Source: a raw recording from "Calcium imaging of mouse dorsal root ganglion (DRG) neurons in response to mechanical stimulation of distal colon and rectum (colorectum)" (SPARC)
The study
The authors remove mouse colorectum with spinal nerves and attached T12 to S1 ganglia, keep them in 32–34°C Krebs solution, stimulate the colorectum by distension, mucosal shear or chemicals, and image the ganglia to find which sensory neurons respond and where they lie.

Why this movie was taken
It is one of many recordings across ganglia and mice, not chosen for what it shows. It is a live T12 ganglion of mouse 20200826 (zymosan group; treatment not described), still connected to the colorectum. VGLUT2 sensory neurons express GCaMP6f (brighter when calcium rises); only a small share of a ganglion's neurons serve the colon. Stimulus, inferred from the file name: probably graded distension, 15 to 60 mmHg; onset times not recorded. Left: widefield fluorescence, reduced in size. Right: same field, aligned, each spot's rise over baseline relative to its surroundings (black none, white 6%), lightly smoothed; it hides field-wide changes, and focus shifts, movement, debris or dust can light it up. 175 frames, one kept in 7 of 1225, so brief events can be missed. No time stamps (complete recordings in this series last about 30–35 s); scale not recorded.

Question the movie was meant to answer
Do any neurons in this ganglion change their calcium signal during the recording, and if so which, when and for how long?

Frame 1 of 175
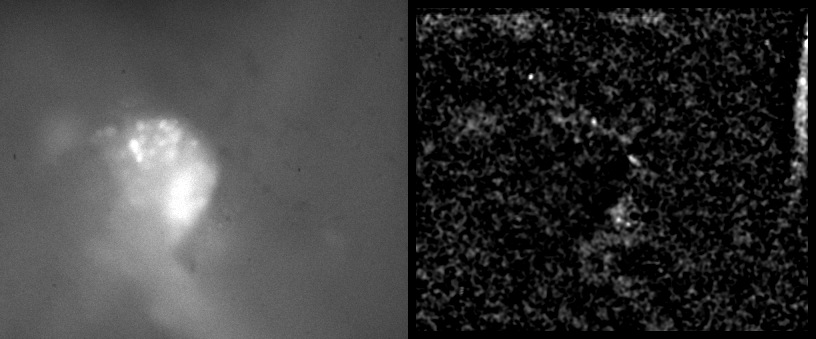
The T12 ganglion houses the cell bodies of sensory neurons, each normally wrapped in satellite glia and sending one axon that splits toward the periphery and the spinal cord. In colon afferents, stretch of the gut wall opens mechanically gated channels in the endings, and the resulting spikes travel up the nerve. Spikes that invade the soma open voltage-gated calcium channels, and GCaMP6f in the VGLUT2 neurons brightens as calcium enters, then dims as pumps and stores clear it. Probable graded distension would therefore test which few somata here serve the colon, and whether they respond at low or only at high, potentially noxious pressure.

At the start, the ganglion appears as a bright rounded mass with a paler band, probably nerve or root, leaving it. Small round somata are resolved at one end, while the rest blurs into a diffuse glow from deeper, overlapping cells. A few somata are strikingly bright, which could mean high GCaMP expression, raised resting calcium or damage; brightness alone does not show firing. No soma shows a convincing calcium rise: the change map holds only scattered specks and weak patches, and its brightest strip lies at the field border, outside the ganglion, probably from alignment.

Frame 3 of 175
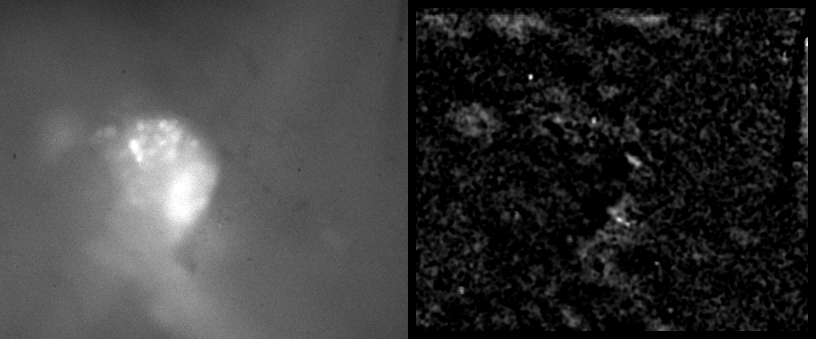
The sensory neurons show no detectable calcium response over this interval. The resolved somata keep the same relative brightness and no soma-shaped rise appears among them, although the very brightest ones sit at the top of the recorded scale, so a further rise there could not show. Either no pressure step has reached the colon yet, or none of the visible neurons responds to the pressure present; without onset times these cannot be separated. If this recording has the usual length, the interval lasts only about 0.4 s. GCaMP6f is generally fast enough to report a strong spike burst in that time, but isolated spikes could go unseen under the widefield glow.

The weak signals that persist lie along the ganglion's rim and in a blurred patch beside it, rather than on single somata. The dust images stay put, so the ganglion is not moving; a position or focus that differs from the map's baseline probably explains these signals better than firing. The border strip shrinks without any change in the neurons, supporting the earlier alignment reading.

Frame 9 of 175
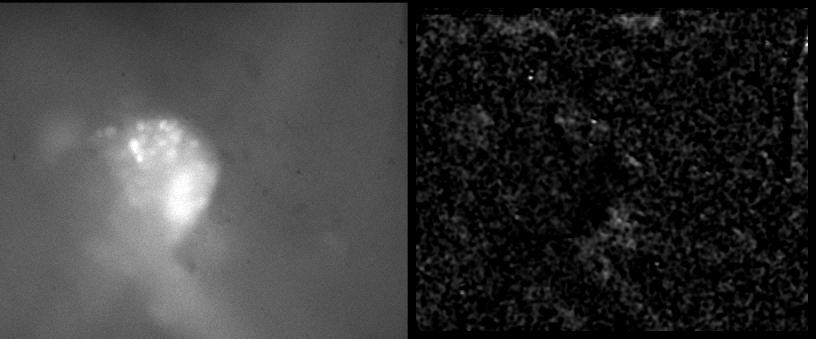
The ganglion holds still for most of this interval and then, in the last two kept frames, starts to move for the first time; the sensory neurons show no detectable calcium response. The fixed dust images begin to slide relative to the aligned tissue, by roughly a third of a soma diameter at the end. A colon starting to fill could pull the ganglion through its attached nerve, so this may be the first mechanical sign of a pressure step, but bath flow or stage movement is not excluded.

The weak signal along the ganglion's rim and in the blurred patch beside it fades in both places together just as the movement begins. Their shared timing with the displacement fits altered position or focus better than calcium clearance in individual neurons. No resolved soma develops the soma-sized rise that a strong spike burst invading the cell body would produce, though the brightest somata are clipped, and weak firing or activity in deeper, blurred cells could be missed. The border strip flares again and subsides before the movement, with no counterpart in any soma.

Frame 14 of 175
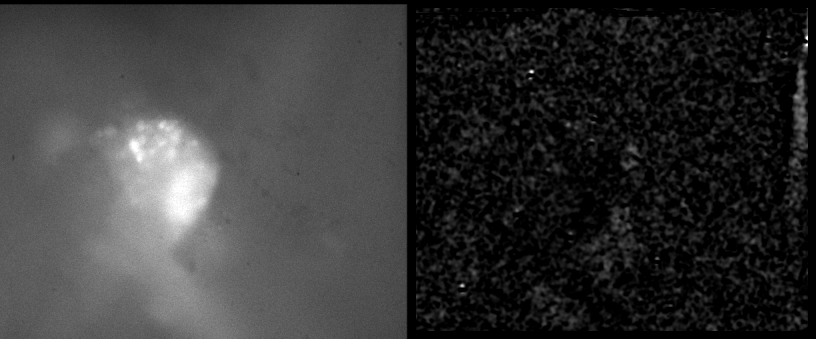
The ganglion completes its first displacement and then holds, and the sensory neurons still show no detectable calcium response over roughly another second, if the recording has the usual length. The dust images slide on for about two kept frames, to a little over half a soma diameter from where they began, and then stop. Movement that reaches a level and stays there suits a sustained pull, such as a filled colon drawing on the nerve, better than a passing tug, though nothing here reports pressure.

None of the resolved somata develops a soma-sized rise during the pull or just after it. The very bright ones cannot settle the matter, because they are still clipped at the top of the recorded scale. The blurred patch beside the ganglion has faded into the noise, while a faint signal lingers on the rim and where the ganglion meets the paler band; it follows edges rather than round cell bodies, so displacement explains it better than firing. The border strip comes, goes and returns, a repeating flicker that had begun before the ganglion moved, so it is probably unrelated to the pull and carries no neuronal information.

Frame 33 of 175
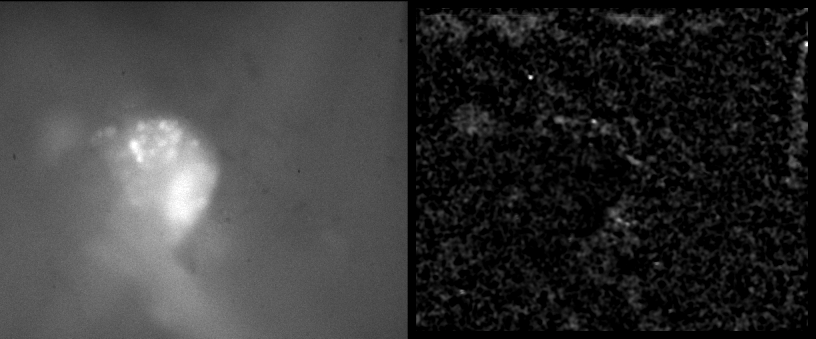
The ganglion stays at its displaced position for almost the whole of this interval, then returns most of the way to where it began within the last two kept frames. Counting from its first movement, the displacement has lasted about 4 to 5 s if the recording has the usual length. In an earlier colon preparation of this kind, distension was given as 5 s pressure steps (PMC6513768), so the hold and its abrupt end are probably one pressure step and its release.

No resolved soma develops a rise during the hold or at the release. A low-threshold stretch afferent would be expected to brighten as its own round cell body while the pressure lasts. Instead, weak signal reappears only as the tissue goes back: along the upper rim beside the resolved somata, on the lower flank and in the blurred patch next to the ganglion, the same places that carried it at the start. Gains tied to the starting position, some of them outside the ganglion, fit position or focus rather than firing. The very bright somata remain partly clipped, so a response confined to them could be hidden.

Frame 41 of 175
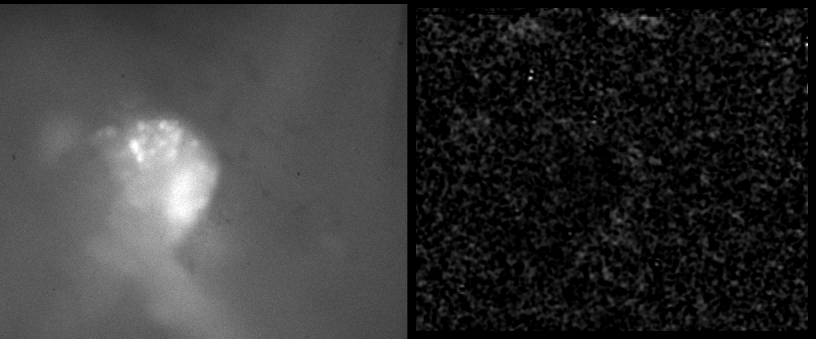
The ganglion rests at its starting position for a little over a second, if the recording has the usual length, and is then displaced again within a single kept frame; no sensory neuron shows a convincing calcium response. The dust images are back where they began and stay there, then jump in the same direction as in the first displacement and by about the same distance. The interval between the two onsets is roughly 6 s. A second sudden pull in the same direction after a short rest suits a second pressure step reaching the colon, though the pressure itself is not recorded.

The weak gains on the upper rim, the lower flank and in the blurred patch beside the ganglion last exactly as long as the rest, then drop together to near noise as the tissue moves. Calcium clearance should not look like this: each soma would dim along its own decay, usually over several hundred milliseconds or more in sensory cell bodies. No soma-shaped rise accompanies the onset of the second pull, when a rapidly adapting stretch afferent would be expected to fire hardest.

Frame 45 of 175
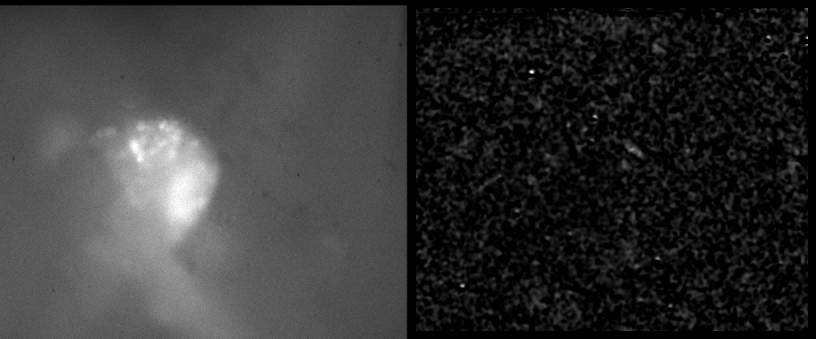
The ganglion is pulled slightly further at the start of this interval and then holds, now displaced by about three-quarters of a soma diameter and so further than the first time. The sensory neurons still show no convincing calcium response over roughly another 0.7 s, if the recording has the usual length. A larger displacement would fit a higher pressure step, the order in which graded distension is usually given. If so, this step has also not visibly recruited the resolved somata.

At about the same time a faint, narrow streak strengthens beside the ganglion's outer edge, next to the resolved somata. It lies a little apart from the streak seen there while the ganglion was at rest, offset in the same direction and by about the same amount as the paired dust images. That is how a dark mark fixed in the optics would appear when tissue slides beneath it, so the streak is probably not a cell at all. A weak response in a soma at the margin is not strictly excluded, but it would need a round outline that stays with the tissue.

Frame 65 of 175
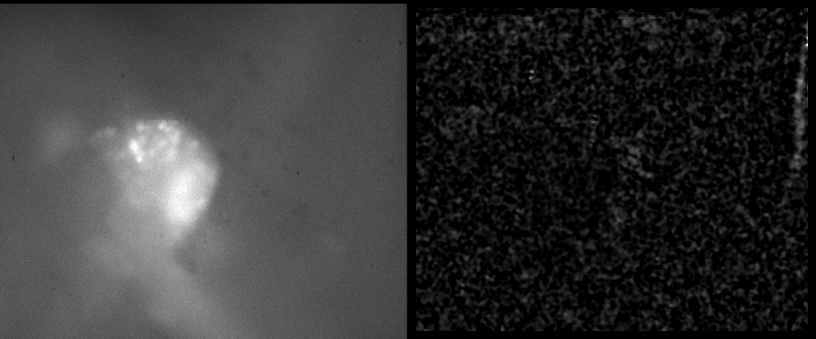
The ganglion holds its second, larger displacement for almost the whole interval and begins to return in the last kept frame. From its onset the displacement has lasted about 4 to 5 s if the recording has the usual length, matching the first, which fits a second timed pressure step and its release. No sensory neuron shows a convincing calcium response: the resolved somata keep their relative brightness through the hold, against the sustained rise expected of a slowly adapting stretch afferent.

The streak at the outer edge meets the test set earlier, and the result goes against firing. It persists with only flicker for as long as the tissue is held, joined by a smaller patch just inside the rim, and both break up as soon as the ganglion moves, when the dust signals also weaken and the border strip flares. A neuron driven by pressure would also fall silent at release, so timing alone does not decide; but calcium should leave the soma over several frames, whereas this signal falls with the displacement itself, and its narrow outline behaves like the dust.

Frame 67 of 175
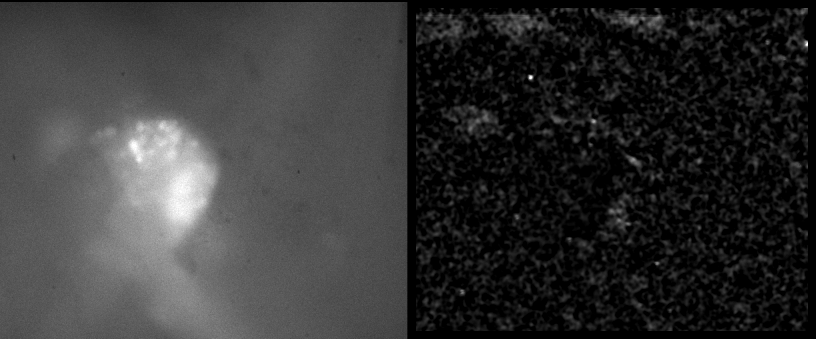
The ganglion completes most of its second return, and no sensory neuron shows a convincing calcium response over about 0.4 s, if the recording has the usual length. The dust images come back almost to where they began but stop short by roughly a fifth of a soma diameter, so the tissue may be creeping under repeated pulling. The resolved somata keep their relative brightness.

The streak on the outer rim does reappear, which was the condition set for a masked response. But it returns as a narrow line at the place it occupied during the previous rest, together with weak gains on the lower flank, in the blurred patch beside the ganglion and along the far field margin. All of these accompanied the earlier resting position. Somata firing in the ganglion could not brighten separate places outside it, and a distension afferent should be quietest when the pull is released. A feature that depends on position explains the return better than a marginal soma.

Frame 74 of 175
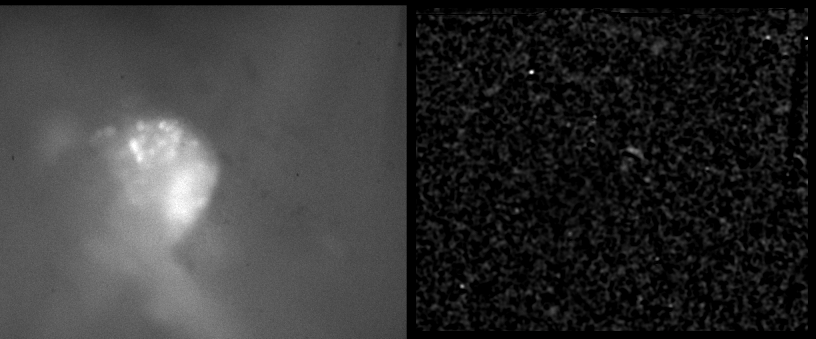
The ganglion rests near its starting position for a little over a second, if the recording has the usual length, and is then pulled away again within one kept frame. No sensory neuron shows a convincing calcium response. This third pull has the same direction as the first two and begins after the same interval, about 6 s from the last onset, which makes a programmed series of colon distensions more likely than random drift or spontaneous gut contraction.

The weak gains on the lower flank, in the blurred patch beside the ganglion and along the far field margin last through the rest and are almost gone once the pull arrives, as before. A pinpoint beside the upper somata vanishes too; it is smaller than a cell body and shifts as the dust does, so it is probably debris.

The rim signal alone survives, bending into a short arc as it changes from its resting to its displaced place. Calcium rising through a cell body should fill a rounded profile that stays with the tissue, so this arc is more likely an optical mark crossing the rim. The resolved somata stay at baseline through the onset.

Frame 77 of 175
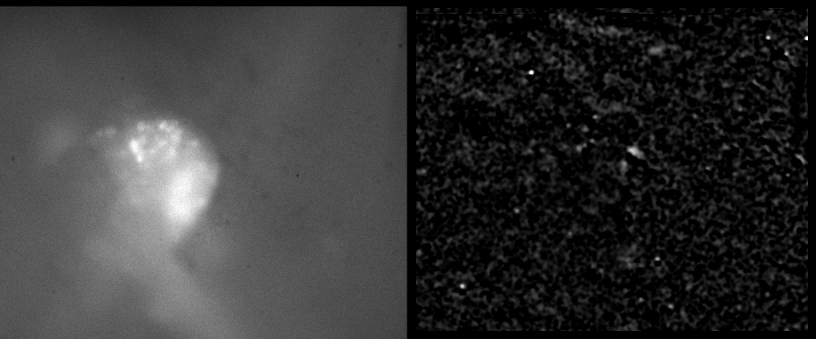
The ganglion is pulled a little further and then held, and no sensory neuron shows a convincing calcium response over roughly half a second, if the recording has the usual length. It now lies nearly one soma diameter from where it started, the largest displacement so far. If each pull follows colon pressure, the pressure has risen a third time without visibly recruiting the resolved somata.

The arc at the outer rim strengthens, mostly in the first part of the interval, and becomes a more compact wedge. A patch just inside the rim, tiny specks among the upper somata and a faint patch on the lower flank gain with it, as do weak diffuse bands outside the ganglion, where no resolved somata lie. A dark gap borders the wedge. Gain paired with loss is what a dark mark leaves when tissue slides beneath it; calcium entry should brighten a cell body without dimming its neighbour.

The wedge's rounder outline keeps a weak marginal soma possible, but it shares its onset with the movement and with marks well outside the ganglion.

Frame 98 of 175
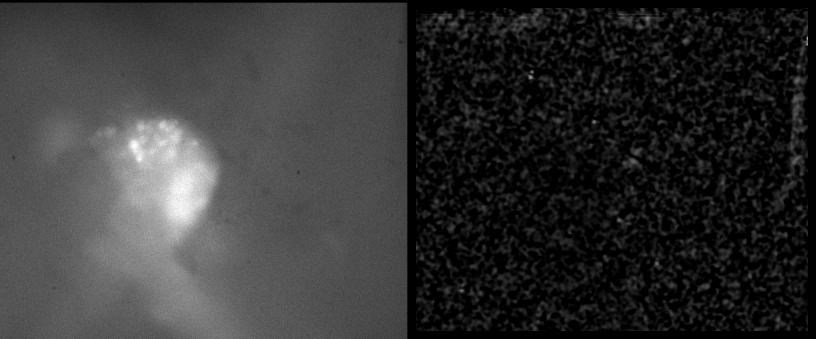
The ganglion holds its third displacement for most of this interval, then returns most of the way within about 0.2 s, and no sensory neuron shows a convincing calcium response. From onset to release the displacement again lasts about 4 to 5 s if the recording has the usual length, as did the two before it, while its size has grown each time. Equal holds of increasing size are what graded distension should produce if a filling colon draws on the nerve.

The rim wedge now meets the test set for it. It stays compact with only small flicker while the tissue is held, then collapses to a faint trace together with the specks among the upper somata, the lower-flank patch and the diffuse bands outside the ganglion. Dust signals weaken and the border strip flares at the same time. A firing soma should have kept some decay of its own, so a marginal neuron is an unlikely source.

The resolved somata keep their relative brightness during the hold and at the release. The very bright ones are by now mostly below the top of the recorded scale, so a large response in them should have been visible.

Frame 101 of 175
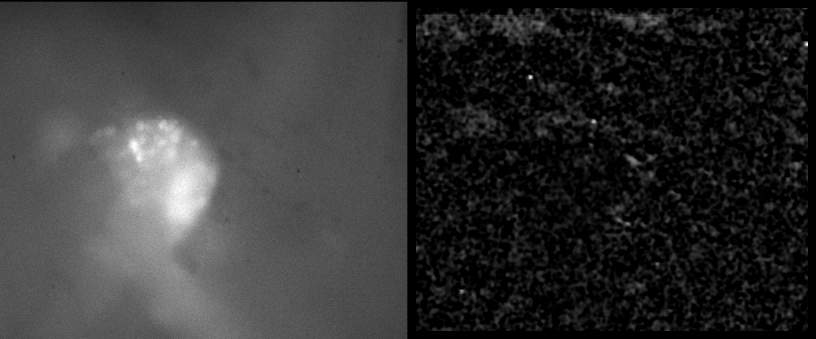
The ganglion finishes its third return and settles just short of its starting position, and no sensory neuron shows a convincing calcium response over about half a second, if the recording has the usual length. The dust images move only slightly more in the same direction and then stop, again about a fifth of a soma diameter from the start. Weak gains come back within one kept frame in the blurred patch beside the ganglion and along its upper rim, then hold nearly level, as they did in each earlier rest.

GCaMP6f could rise that quickly in a strongly firing soma, so speed alone does not decide. But these gains appear when the pull is released rather than applied, the opposite of what a distension afferent should do. The rim gain is also a diffuse band rather than round cell bodies, and it shares its onset with a structure outside the ganglion. The pinpoint at the rim is smaller than a soma and behaves like the dust, so it is probably debris. The resolved somata keep their relative brightness; weak firing beneath the band cannot be excluded.

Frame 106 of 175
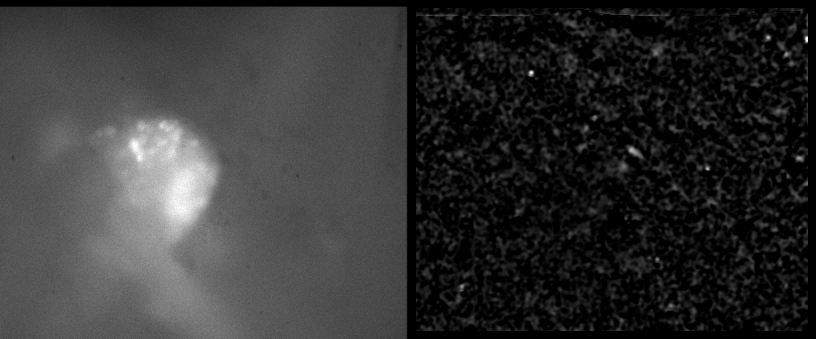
The ganglion rests for most of this interval and is then pulled away for a fourth time, within one kept frame, and no sensory neuron shows a convincing calcium response. The onset comes about 6 s after the third, keeping the earlier rhythm if the recording has the usual length, and the tissue is already displaced by nearly a soma diameter. If the earlier pulls were 15, 30 and 45 mmHg, this would be the 60 mmHg step, but the pressure itself is not recorded.

The weak gains in the blurred patch beside the ganglion and along its upper rim last until the pull and fade together within about 0.4 s. As they disappear, the thin streak on the outer rim thickens into a wedge, with a faint patch just inside it, the pair that accompanied the third displacement.

Firing at each pull is exactly what a stretch-sensitive colon afferent would do, so repetition alone does not rule out a marginal soma. What argues against one is that the wedge lies where a dark mark sits and shifts with the dust rather than with the tissue. The resolved somata, including the very bright ones, keep their relative brightness.

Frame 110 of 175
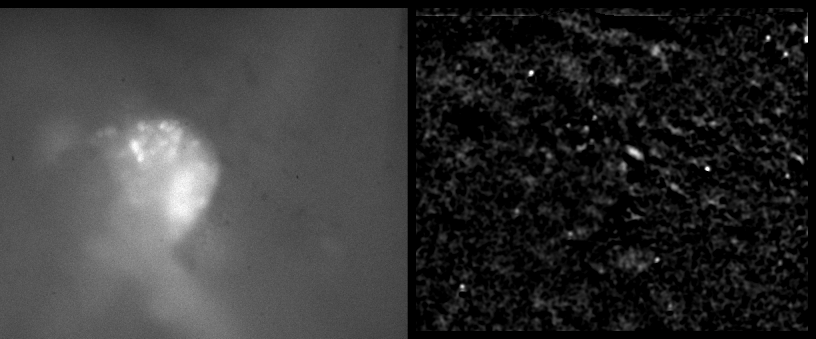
The ganglion moves further in the first kept frame or two and then nearly holds, now displaced by about one soma diameter, the furthest so far. No sensory neuron shows a convincing calcium response over roughly 0.7 s, if the recording has the usual length. Probable colon pressure at its highest step should recruit high-threshold muscular afferents as well as low-threshold ones, each as a separate round soma with its own rise. None appears among the resolved cells.

The rim wedge gains most of its strength within one kept frame, then stays nearly level. Specks among the upper somata, a diffuse patch by the lower flank and bands outside the ganglion emerge over the same first frames, as dust signals sharpen. This is the set of gains that held during the third displacement and vanished at its release; it is now stronger, as the displacement is larger. A set that assembles together, including where no somata are resolved, and scales with distance moved points to displacement rather than calcium, although a weak response hidden beneath the wedge or specks remains possible.

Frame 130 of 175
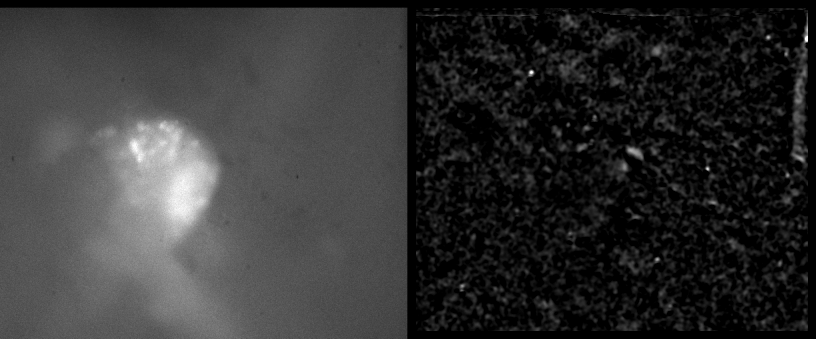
The ganglion is held at its largest displacement for most of this interval, creeping slightly further, and starts to return in the last kept frame. If the recording has the usual length the fourth displacement lasts 4 to 5 s, like the others. No sensory neuron shows a convincing calcium response, even during what is probably the highest colon pressure.

Narrow streaks beyond the outer rim strengthen, where no somata are resolved, and run roughly parallel to one another. GCaMP-filled axons could in principle brighten as lines, but these streaks do not travel with the ganglion: like the dust, they stay fixed in the field while the tissue slides past, so they are probably marks in the optics. The rim wedge belongs to the same family by its outline and its paired dark gap. Streaks and wedge fade together in the last frame as the pull eases, while the border strip flares.

The upper edge of the ganglion looks slightly crisper during the hold than at rest, so the pull probably changes focus a little too. The resolved somata, including the very bright ones, keep their relative brightness, so the pull has not visibly recruited them.

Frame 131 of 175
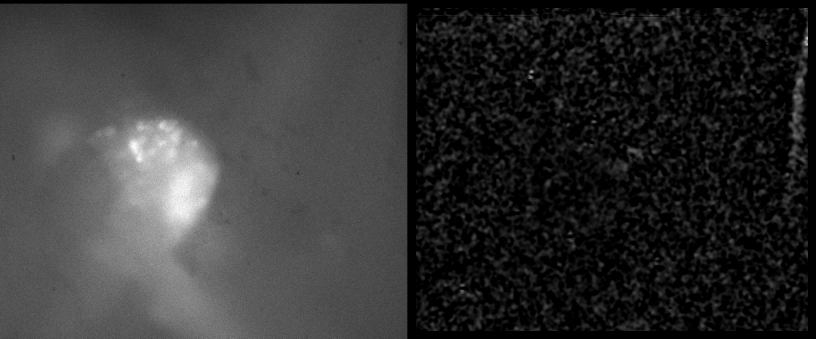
The ganglion makes the fastest part of its fourth return, covering about half the distance in this single kept step, about 0.2 s if the recording has the usual length. It is not yet back at its starting position. No sensory neuron shows a convincing calcium response at this release, when stretch receptors in the gut wall should be unloading.

The rim wedge drops to a faint trace, and the patch just inside it and the specks among the upper somata fade with it. Dust signals break into paired dots, as they do whenever the tissue lies between its rest and displaced places. The near-empty map here therefore marks the middle of the movement, which is close to the map's baseline, rather than the return to rest. Calcium clearance from a sensory cell body usually takes longer than this and would not bring neighbouring signals down in step, so the loss follows the displacement. The resolved somata, including the very bright ones, keep their relative brightness.

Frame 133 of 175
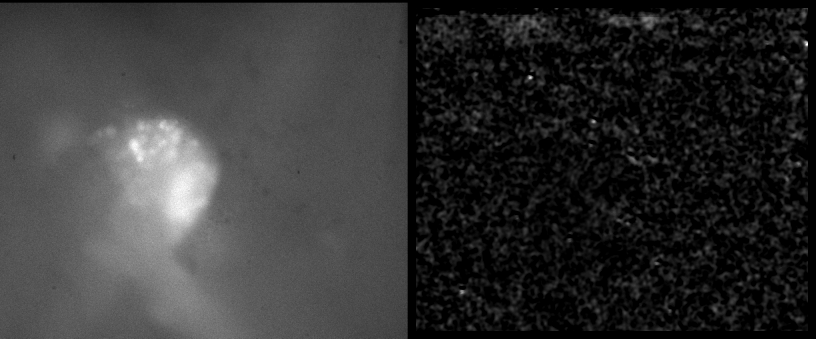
The ganglion keeps moving in the same direction and nears its resting position, more slowly now, and no sensory neuron shows a convincing calcium response over about 0.4 s, if the recording has the usual length. A fast recoil followed by a slower tail would suit viscoelastic tissue relaxing after a pull; that is an inference from the movement alone. The paired dust signals sharpen toward single points, the border strip collapses and weak bands appear along the far field margin, where no somata are resolved. All of these mark the resting position in the earlier cycles.

The patch just inside the rim sinks into noise while the outer-rim trace becomes a thin, broken line, passing from its displaced to its resting place. Calcium entering a marginal soma should fill a rounded profile, so an optical mark remains likelier. A pinpoint beside the upper somata brightens with the dust but is smaller than a cell body, so it is probably debris. The resolved somata, including the very bright ones, keep their relative brightness, with no delayed rise after release.

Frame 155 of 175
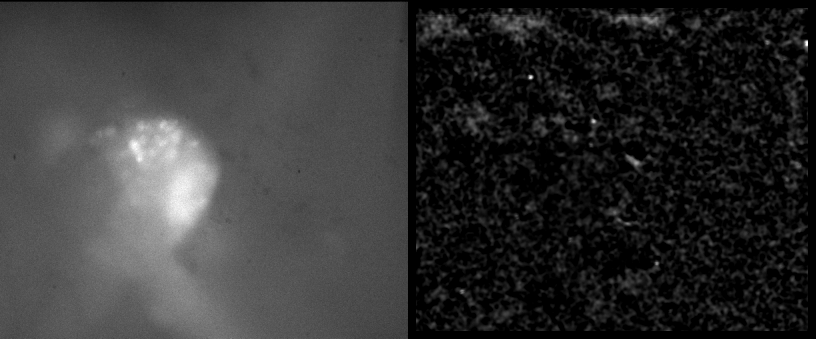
The ganglion settles through the last of its return early in this interval and then rests, and no sensory neuron shows a convincing calcium response over roughly 4 s, if the recording has the usual length. It stops about a fifth of a soma diameter from where it started, as after the two previous pulls, so the tissue has probably crept a little. No fifth displacement comes when the earlier rhythm would have predicted one, which fits a series of four steps that has ended.

The broken line on the outer rim becomes a short, compact streak within about 0.7 s, as the blurred patch beside the ganglion gains. Both then persist with flicker, alongside weak gains on the lower flank and at the far field margin, as in every earlier rest. A slowly adapting colon afferent could sustain calcium during a pressure hold, but it should not do so after release, so this plateau argues against a marginal soma. The resolved somata, including the very bright ones, keep their relative brightness, and none shows an after-discharge strong enough to see.

